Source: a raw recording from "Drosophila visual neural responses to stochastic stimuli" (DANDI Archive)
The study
The authors image neurons of the motion-detection circuit in the optic lobe of living fruit flies by two-photon microscopy during visual stimulation. They alter ion channel expression in single cell types to ask how the timing of inputs to the direction-selective cells T4 and T5 relates to speed tuning. Tm3 is an excitatory medulla input to T4.

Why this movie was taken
It is one of many recordings, collected to measure the responses of each cell type with and without manipulation. This is a control female with no manipulation listed; other flies in the set carry RNAi against the channels cacophony or slowpoke in Tm3. Tm3 axons express GCaMP6f (brighter when calcium rises; excitation 930 nm). One grey fluorescence panel. The clip is an excerpt of 59.69 s (195 frames, 4 raw frames averaged in each, about 0.31 s apart), timed from a stated 13 Hz rate; the file's series header says 3 Hz, taken to be an error. Scale, stimulus and stimulus times are not stored. Stored frames appear already motion-corrected, so black margins or jumps can occur; no bleaching correction, light smoothing, fixed contrast. Horizontal stripes or uniform flicker are probably stray stimulus light. The clip was not chosen for its content and may be uneventful; orientation may be rotated or mirrored.

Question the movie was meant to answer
Does calcium fluorescence in Tm3 axons of a control fly change over time during the session, and if so, where and with what time course?

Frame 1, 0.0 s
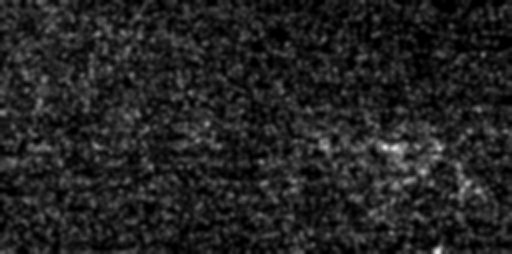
Tm3 neurons carry brightness-increase (ON) signals through the fly's medulla. From other work, each Tm3 takes input largely from the lamina cell L1 in the outer medulla and sends an axon inward to layers M9-M10, where it excites T4 dendrites, and on to the lobula. Light increments depolarize the terminals, voltage-gated calcium channels such as cacophony open, and the calcium that enters drives transmitter release; the calcium-activated potassium channel slowpoke helps repolarize them. Both channels can therefore shape how fast the Tm3 signal rises and falls, and so the timing of T4's inputs. This unmanipulated fly supplies the normal reference, with GCaMP6f reporting axonal calcium more slowly than the voltage itself changes.

At this moment most of the labelled arbor sits close to the detection noise, as expected for axons with low calcium and a dim indicator. A pair of adjoining spots stands out, with fainter patches around it and another bright spot cut off by the edge of the field; these are probably axonal swellings or terminals. One frame cannot tell whether they hold more calcium or simply more indicator, or lie better in focus, so this is only a starting level, with the stimulus state unknown.

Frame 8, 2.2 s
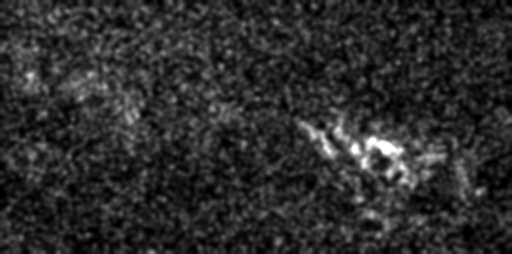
The Tm3 axon terminals brighten abruptly at the end of this interval, probably because ON input depolarizes them and calcium enters several swellings together. For about 1.5 s the GCaMP6f signal only wavered near noise. The core row then begins to rise at 1.8 s and by 2.2 s is about twice its starting level, while the ring beside it, the neighbouring slanted processes and some distant patches brighten with it.

The light in the scene changes at the same moment. Until 1.5 s the background is steady and finely striped, as constant display light would leave it; by 2.2 s the striping weakens and the background away from the axons is about half as bright again. That background is probably stray stimulus light, so a brighter display is a likely trigger. It adds too little to explain the far larger gain in the terminals.

No empty margin opens here, so a shift of the tissue is not needed to explain the rise. Medulla columns map visual space, so terminals that respond together probably belong to columns looking at the stimulated region.

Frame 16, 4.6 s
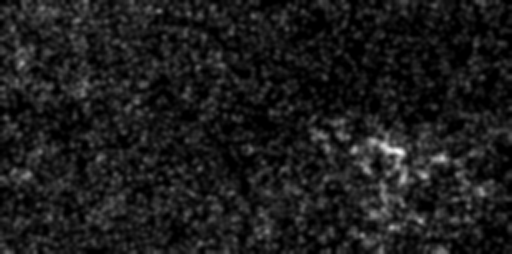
The Tm3 terminals probably go through repeated calcium entry on a declining average, not one load being cleared. The core row reaches its brightest at about 2.5 s, dips at 3.4 s, partly recovers at 3.7 s and is much dimmer by 4.6 s. The slanted process and some distant patches rise and fade with it, nearly in place, so the response is shared by more than one cluster.

The background away from the axons flickers from frame to frame in this interval, after being steady before 1.8 s. It is highest at 2.5 s, again raised at 3.4-3.7 s, and darkest at 4.6 s. If this is stray display light, the terminals are following a stimulus whose brightness keeps changing. In a calibration at 20 °C, GCaMP6f lost half its signal in about 0.3 s once calcium was removed (PMC5138832), so a 2 s decline would need continued input, which a flickering stimulus can supply.

Stray light also adds directly to the recorded signal, but its swings are much smaller than those of the row. The row's bright swellings are clipped, so the true peak is larger than it looks.

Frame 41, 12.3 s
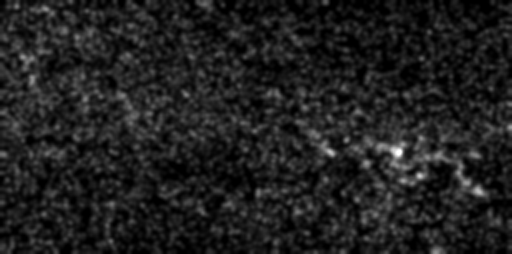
The Tm3 terminals have a second, weaker wave of activity and then fall to a low level for about 4.5 s, probably because the changing stimulus gives way to a steady one. Several swellings brighten together from 5.5 to 6.8 s as the background light recovers from a dark spell. By about 7.5 s the core row is near its starting level, and it stays within noise of that level to 12.0 s.

The background explains the phase best. While the terminals were active its brightness jumped between frames; from about 7.1 s it settles at a nearly constant level and the fine striping returns, as at the very start. Striping therefore probably marks constant display light, when ON cells lack brightness increments to drive calcium entry. Dim terminals during striping are what this predicts.

Empty margins at 9.5-10.2 s show that the tissue shifted, and the neighbouring process stands out then while the slanted one fades, so focus did tilt briefly. Single dim frames are too noisy to read other exchanges, and averaged over the low phase the arbor keeps its usual layout. One swelling is brighter at 12.3 s, but the row as a whole has hardly risen.

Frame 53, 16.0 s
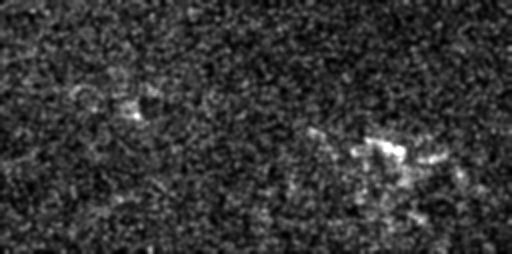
The Tm3 terminals are driven again in separate bursts, probably by a stimulus whose brightness has begun to vary once more. The core row stays low to 13.5 s, jumps at 13.8 s together with the slanted and neighbouring processes, falls by 14.5 s, and recovers to its strongest level of this interval at 16.0 s.

The striping has faded and the background fluctuates again. It is darker just before 13.8 s, bright at 13.8-14.2 s, dark at 14.8 s and brightest at 16.0 s. If it is stray display light, both bursts coincide with brightness increases, which is how an ON cell should behave. A distant swelling beside a round dark gap also brightens at 16.0 s, as expected if separate columns receive the same change in light. The terminals gain far more than the background, so stray light alone does not make the bursts.

Empty margins from 14.5 to 15.4 s show a real shift of the tissue. During it the short neighbouring process stays prominent while the core and the slanted process are weak, so a tilt in focus probably shaped the trough and made the recovery after it look steeper.

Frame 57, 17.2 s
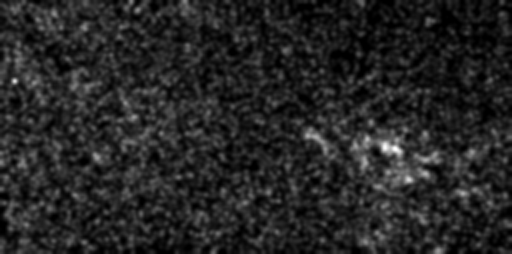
The Tm3 terminals hold a bright state for about a second and then lose their signal, probably because a run of bright stimulus light comes to an end. The core swellings peak at about 16.3 s, remain bright through 16.9 s, and drop by about a third at 17.2 s while keeping nearly the same position.

The background stays high from 16.0 to 16.9 s and falls to its steady level at 17.2 s, so input and response seem to end together. Calcium channels would then close and extrusion take over. In a calibration at 20 °C, GCaMP6f lost half its signal about 0.3 s after calcium was removed (PMC5138832), and the drop here is compatible with that. Part of the drop is simply the lost stray light, but the row loses more than the background.

The surrounding swellings waver within the bright second, weaker at 16.6 s and partly back at 16.9 s, and the distant swelling beside the dark gap weakens and recovers in the same way. No margin opens, so noise or small differences in input are as likely as focus.

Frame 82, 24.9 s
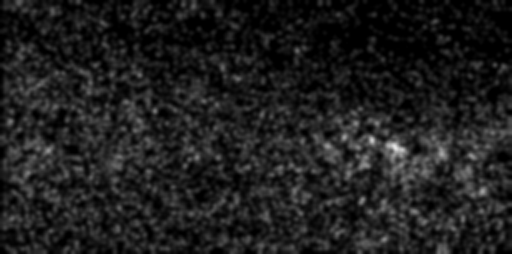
The Tm3 terminals rest for about 4.5 s and are then driven again, probably because steady light is followed by a new period of changing light. The core row falls to its low level by 17.8 s, stays there to about 21.8 s, and rises at 22.2-22.5 s together with the slanted process. A stronger burst follows at 23.4-23.7 s, and by 24.9 s the row has dimmed again.

The background repeats its earlier pattern. It is nearly constant and striped during the low, then starts to jump between frames at about 22.5 s, bright at 23.4 s and dark at 24.9 s. Activity has now begun near 2, 12 and 22 s, each time with a return of the flicker, so the terminals are probably locked to a stimulus cycle of about 10 s. Sustained low calcium is then the expected state between bouts, and bleaching or lasting indicator loss cannot explain the recovery.

Margins at 20.0-20.6 s show that the tissue moved, and the row is at its faintest there, so focus deepened part of the low. The low began well before that movement and outlasted it, and averaged over the low the arbor lies in its usual place.

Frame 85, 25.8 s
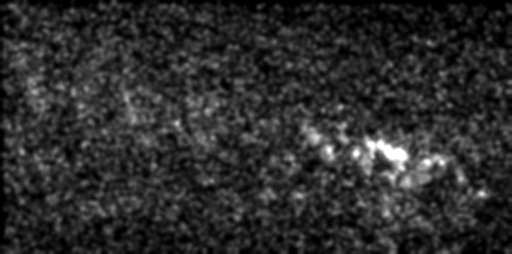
The Tm3 terminals brighten in steps over about 0.9 s, probably as they follow a stepwise increase in stimulus light. Two core swellings sharpen at 25.2 s and strengthen at 25.5 s as the slanted and neighbouring processes become distinct. By 25.8 s the core row merges into one clipped band.

The background climbs through the same frames, from one of its darkest levels at 24.9 s to more than twice that by 25.5 s. If this is stray display light, a brightness increase comes before the largest step in the terminals and lasts into it, as expected when ON input opens calcium channels and GCaMP6f reports the calcium slightly later. Stray light adds to the recorded signal too and could account for perhaps a quarter of the row's rise, but not for most of it.

The structures keep their places and no displacement accompanies the climb, so refocusing is not needed. Neighbouring terminals rising together fit ON input shared by adjacent columns.

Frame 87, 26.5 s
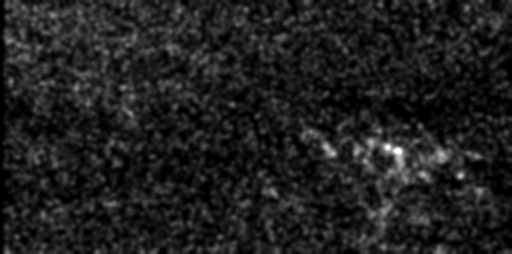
The Tm3 terminals fall from their peak over about 0.7 s, probably as calcium channels close and pumps and exchangers clear the calcium. The bright band breaks up by 26.2 s into two core swellings, which shrink further by 26.5 s while staying nearly in place, and the flanking processes dim with them. A decline of several hundred milliseconds suits GCaMP6f, so with the preceding climb this is a calcium-like episode.

The background away from the axons has dropped from its 25.8 s level by 26.2 s and darkens around the cluster by 26.5 s. The loss of input probably starts the fall, and the loss of stray light adds a little to it.

The core outlasts its neighbours, perhaps because it took in more calcium or holds more indicator. Its signal is clipped at the peak, so neither a decay rate nor a fair comparison with the flanks can be read. A faint branching process below the cluster becomes clearer at 26.5 s, but with no displacement in these frames a single noisy appearance does not show a focus change.

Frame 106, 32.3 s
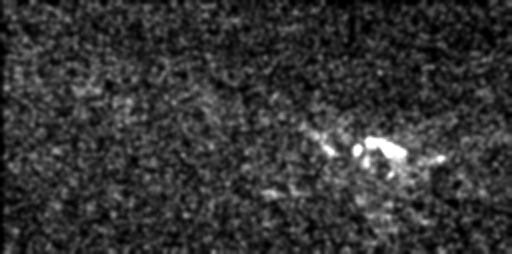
The Tm3 terminals spend about 4.5 s at rest and then rebound strongly, probably through a large calcium entry as the stimulus starts to vary again. After a small rise at 26.8 s the core falls to its lowest at 27.4-28.0 s and stays low to 31.7 s. It begins to rise at 32.0 s and by 32.3 s is a clipped, continuous band, while an adjoining swelling, the slanted process and a process on the opposite flank brighten with it.

During the low the background is nearly constant and striped; at 32.3 s it jumps and the striping is gone. This is the same sequence as near 2, 12 and 22 s, so the rebound arrives on the roughly 10 s cycle. The striping at 30.5 s fits this: it marks steady light, in which an ON cell has little to respond to. The background gain is far smaller than that of the terminals, so it cannot produce the rebound.

Margins at 26.8-27.7 s show displacement, and the slanted process almost vanishes then, so focus exaggerated the start of the low. The arbor averaged over the whole low has its usual layout, and no displacement accompanies the rebound, which makes low calcium followed by calcium entry the better reading.

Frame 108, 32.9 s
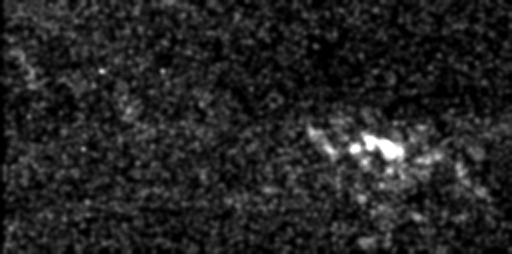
The Tm3 terminals complete their shared rise at about 32.6 s and then begin to fall, probably as calcium entry slows and extrusion starts to win. At that peak the core row widens, the adjoining swelling and a swelling beneath it grow, and the slanted process and the one on the opposite flank brighten too. Simultaneous gain in so many structures that keep their positions fits shared depolarization, and strengthens the calcium reading of the jump before 32.3 s.

The background is already past its maximum at 32.6 s and falls to about half by 32.9 s. If it is stray display light, the brightness increase came first and the terminals peaked about 0.3 s later, a delay that calcium build-up and the indicator could produce.

By 32.9 s the flanking processes have lost much of their signal, while the core is narrower but still clipped, so its real loss is hidden. The flanks may have taken in less calcium or cleared it faster. A beaded process beyond the flank stays at about the same brightness throughout; it becomes easier to see as its surroundings darken, which does not require a focus shift.

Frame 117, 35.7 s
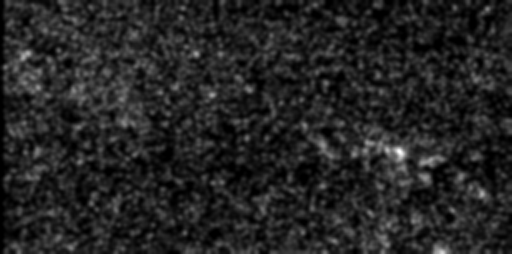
The Tm3 terminals come down from their shared peak unevenly, probably because calcium is extruded while the stimulus still delivers smaller increments. The core band separates into several still-bright swellings by 33.2 s and loses much of its signal by 33.8 s. A modest recovery at 34.2-34.5 s follows, and the row nears its resting level only by 35.1-35.4 s.

The background continues to fluctuate, so the driving light has probably not stopped. It stays moderately bright from 33.2 to 34.5 s and darkens at 34.8-35.1 s, just before the terminals reach their lowest. The decline of about 3 s is therefore a response to changing input, and much longer than GCaMP6f's own decay.

The slanted process follows the core in nearly the same place, and no displacement occurs during the fall. One swelling at the end of the row outlasts the rest, perhaps through more indicator or higher resting calcium. This is one of the more calcium-like declines, but with continuing input and a clipped start it gives no clean decay constant.

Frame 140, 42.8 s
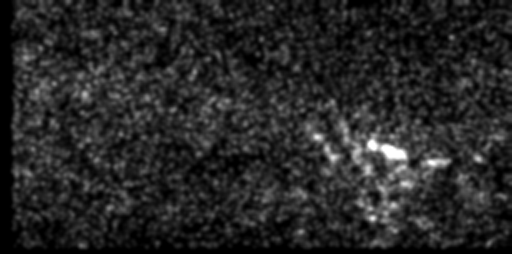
The Tm3 terminals have one more burst, rest for about 5 s, and are then driven strongly again, probably by the next period of changing light. The core row, slanted process and neighbouring processes brighten together at 36.0-36.6 s. By 37.2 s the row is back at its resting level, where it stays to about 42.2 s, and at 42.5-42.8 s it rises steeply to clipping with the processes on both flanks and a patch of small swellings beneath.

The background flickers up to 36.9 s, is nearly constant and striped through the low, and the striping weakens as the terminals light up. This rise comes about 10 s after the one at 32 s, so it fits the same cycle. Resting calcium under steady light is the simplest cause of the low.

Movement has a smaller share. Different strands stand out in single frames of the low, but these are near noise, and their average shows the usual arbor with its core row in place. One swelling below the row is relatively brighter than in other lows, and margins at 37.5-38.5 s and 41.5-42.8 s show displacement, so a modest focus shift is likely. It may have helped the neighbouring process stand out at 42.5 s, but it does not explain a rise across the whole cluster.

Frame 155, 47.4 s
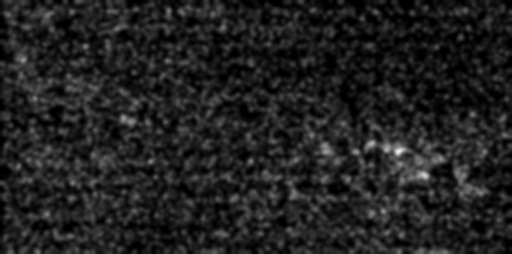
The Tm3 terminals stay active for about 4 s, probably under continuing stimulation, and then return to rest. The core row is brightest at 43.1 s, just after the interval begins, weakens at 43.7 s, recovers at 44.0 s and again at 44.9 s, and then declines in smaller waves. It is close to its resting level at 47.4 s. The slanted process and the neighbouring process stay raised through most of this time.

GCaMP6f falls within several hundred milliseconds once calcium is gone, so activity this long needs repeated or continuing input. The background supports that: it varies between frames through to 46.8 s, then settles to its steady, striped level at 47.1-47.4 s, when the last of the signal fades. The end of the bout therefore probably reflects the end of changing light, with only a little stray light lost.

Empty margins persist to 43.7 s, so focus may have shaped the first dip. After that the row, its flank and the strand that completes a ring beneath it return in nearly the same arrangement at 44.9 and 46.8 s. The row is clearly dimmer the second time while the others are not, which favours a real calcium fall in the row.

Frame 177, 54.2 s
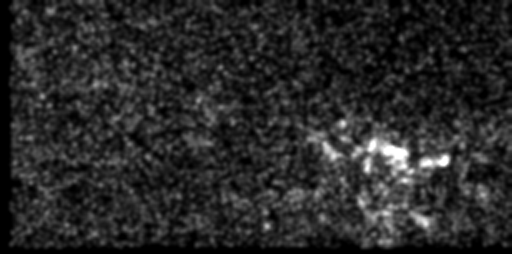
The Tm3 terminals rest for about 4.5 s and then become active again in steps, probably because changing light returns. From 47.4 to 52.0 s the core row is at its resting level. It rises at 52.3-52.6 s with the slanted process, dips at 52.9 s, rises at 53.5 s, dips at 53.8 s and is brightest at 54.2 s, so the recovery is a train of bursts and not one late jump.

The background is steady and striped through the low, loses its stripes at about 52.3 s and then varies. The dip at 52.9 s falls on one of its dark frames. With onsets now near 2, 12, 22, 32, 42 and 52 s, the terminals follow a cycle of about 10 s, roughly half active and half at rest, which an irregular movement of the brain would not produce.

The first bursts come before any displacement, so calcium entry is the better explanation for them. Margins open from 53.5 s, and the process beside the row becomes unusually bright compared with the slanted one, so a tilt in focus adds to the picture by 54.2 s. A beaded process on the far flank, clearest at 50.8 s, keeps about the same average brightness through rest and activity, so it shows little response to this stimulus.

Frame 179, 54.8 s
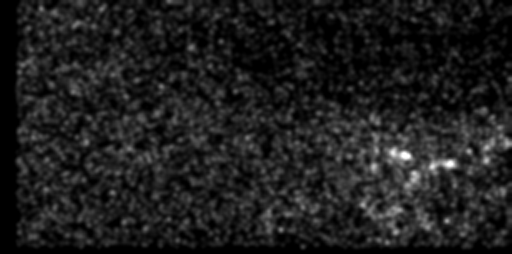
The Tm3 core and the process beside it stay near their peak to 54.5 s and then drop sharply within 0.3 s, probably because the driving light has gone dark while the tissue is also shifting in focus. At 54.5 s the core is one broad, clipped band and the neighbouring process is at its strongest. By 54.8 s the core is two small swellings and the process a thin strand, both almost in place.

The background falls steeply between 54.2 and 54.5 s, about one frame before the terminals do. If this is stray display light, the brightness dropped first, ON input ceased, and calcium extrusion then lowered the signal. Their joint fall fits a shared loss of depolarization.

Focus contributes as well. The displacement is among the largest of the recording, with wide empty margins, and the slanted process on the opposite flank fades already at 54.5 s while the process beside the core remains bright. Earlier displacements also favoured that process over the slanted one, so the tissue probably tilts. The steep drop is therefore not a calcium decay rate.

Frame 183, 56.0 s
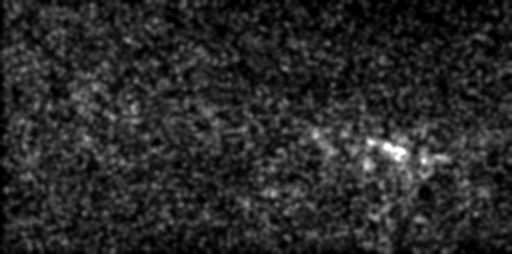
The Tm3 terminals stay partly active after the 54.8 s drop and then recover, probably as the stimulus light rises again and the tissue settles back. At 55.1 s the process beside the core gains two bright swellings and a separate swelling lights up well beneath, while the core keeps one main spot. From 55.1 to 55.7 s the core row changes little overall, and by 56.0 s it is a longer, clipped row again, with the opposite slanted process returning too.

Two influences change together. The background recovers from its dark level to a bright one by 55.7 s, just before the row brightens, which fits ON input restarting calcium entry. The empty margins close over the same time and the balance shifts from the neighbouring process back to the slanted one, which fits the tissue returning to its usual focus. The recovery cannot be divided between them.

The 0.3 s gains at 55.1 s occur while displacement is near its largest, so they are probably different parts of the arbor crossing the focal plane and not separate calcium transients.

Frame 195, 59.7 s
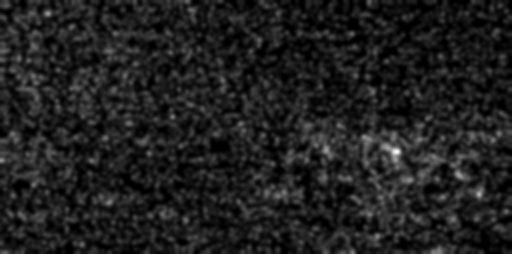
The Tm3 terminals lose their signal and return to rest, probably because the period of changing light ends. The core row is still bright at 56.3 s and drops to its resting level at 56.6 s, as the background goes dark. From 57.2 s the background is steady and striped, and the row stays low to 59.7 s. Calcium entry has then probably stopped and extrusion cleared what remained. Single frames of this low show different strands, but they are near noise and their average shows the usual arbor.

Over the whole minute this cluster has six active periods, beginning near 2, 12, 22, 32, 42 and 52 s and lasting about 5 s each, separated by rests at nearly the same level. The background varies between frames in every active period and is nearly constant in every rest, so the terminals are probably driven by a repeating stimulus seen here only through its stray light. Calcium entry is the main likely cause of these cycles. Movement is real but shows up mainly in a few displaced stretches and does not follow the cycle. The resting level shows no trend, so bleaching or lasting loss of indicator is not evident.

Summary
Tm3 neurons carry ON signals to T4. From other work, L1 feeds them and they make putatively excitatory cholinergic synapses on T4 dendrites (PMC5435463). Light increments should depolarize their terminals and let calcium in through voltage-gated channels, and extrusion and repolarization, aided by slowpoke, should end the signal. GCaMP6f reports a smoothed version of that calcium.

Here a cluster of Tm3 terminals alternates between active and resting periods on a cycle of about 10 s. Activity begins near 2, 12, 22, 32, 42 and 52 s and lasts about 5 s, with the largest signals at 2.5, 16.3, 25.8, 32.6, 43.1 and 54.2 s. The rests between are near one constant level. The background away from the axons jumps between frames in each active period and is steady and striped in each rest, so it probably shows a changing display alternating with a constant one. Inside active periods the terminals brighten about 0.3 s after the background does. Stimulus-driven calcium entry is therefore the main likely cause. Tissue displacement at 9.5-10.2, 14.5-15.4, 20.0-20.6, 26.8-27.7, 37.5-38.5, 41.5-43.7 and 53.5-55.4 s distorts individual bursts.

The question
Yes: GCaMP6f fluorescence in these Tm3 axons changes repeatedly over the session excerpt, and the changes follow a regular time course. After subtracting the background, the core row averages about 1.7 times its resting signal when active and reaches at least 3 times at 32.6 s, where it is clipped. The adjoining swelling, the slanted process and the neighbouring process change with it, and a distant swelling beside a dark gap is also raised in all six active periods. A beaded process on the far flank does not change on average. The rise takes about 0.3-0.9 s, and after the changing light ends the signal returns to rest within about a second, with most of the loss in about 0.6 s. There is no trend across the minute.

Two other control flies show the same cycle of about 10 s in their Tm3 axons, which argues against movement of this one brain as its cause. Averaged over each rest, the arbor has the same layout as when active, so it has not simply left focus.

Limits remain. Stimulus times are inferred from stray light, the pattern shown is unknown, peaks are clipped, and 0.3 s frames are too slow to measure the response delay or a decay constant.

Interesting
First, the terminals follow single fluctuations of stray light, with the best match at a delay of one frame (correlation about 0.5, higher than for any mismatched pairing of active periods). Tm3 calcium may therefore carry the moment-to-moment brightness of a stochastic stimulus. I am fairly sure of the link and unsure of its exact delay. Faster imaging with the logged stimulus would give the temporal filter, to compare with cacophony or slowpoke knockdown.

Second, the far beaded process is as bright as its neighbours at rest but does not respond. It may be an axon whose column looks outside the stimulated region, or a part of the arbor with little calcium entry. Confidence in the difference is moderate, in its cause low. Mapping receptive fields with local flashes would separate these.

Third, displacement repeatedly favours the process beside the core over the slanted process, in rests as well as in active periods. The tissue probably tilts in focus, perhaps when the fly moves; behaviour is not recorded. Displacement in rests (9.5-10.2, 20.0-20.6 s) does not brighten the core, so movement alone does not cause its bouts. A calcium-insensitive red marker and leg tracking would test whether behavioural state also changes the response.

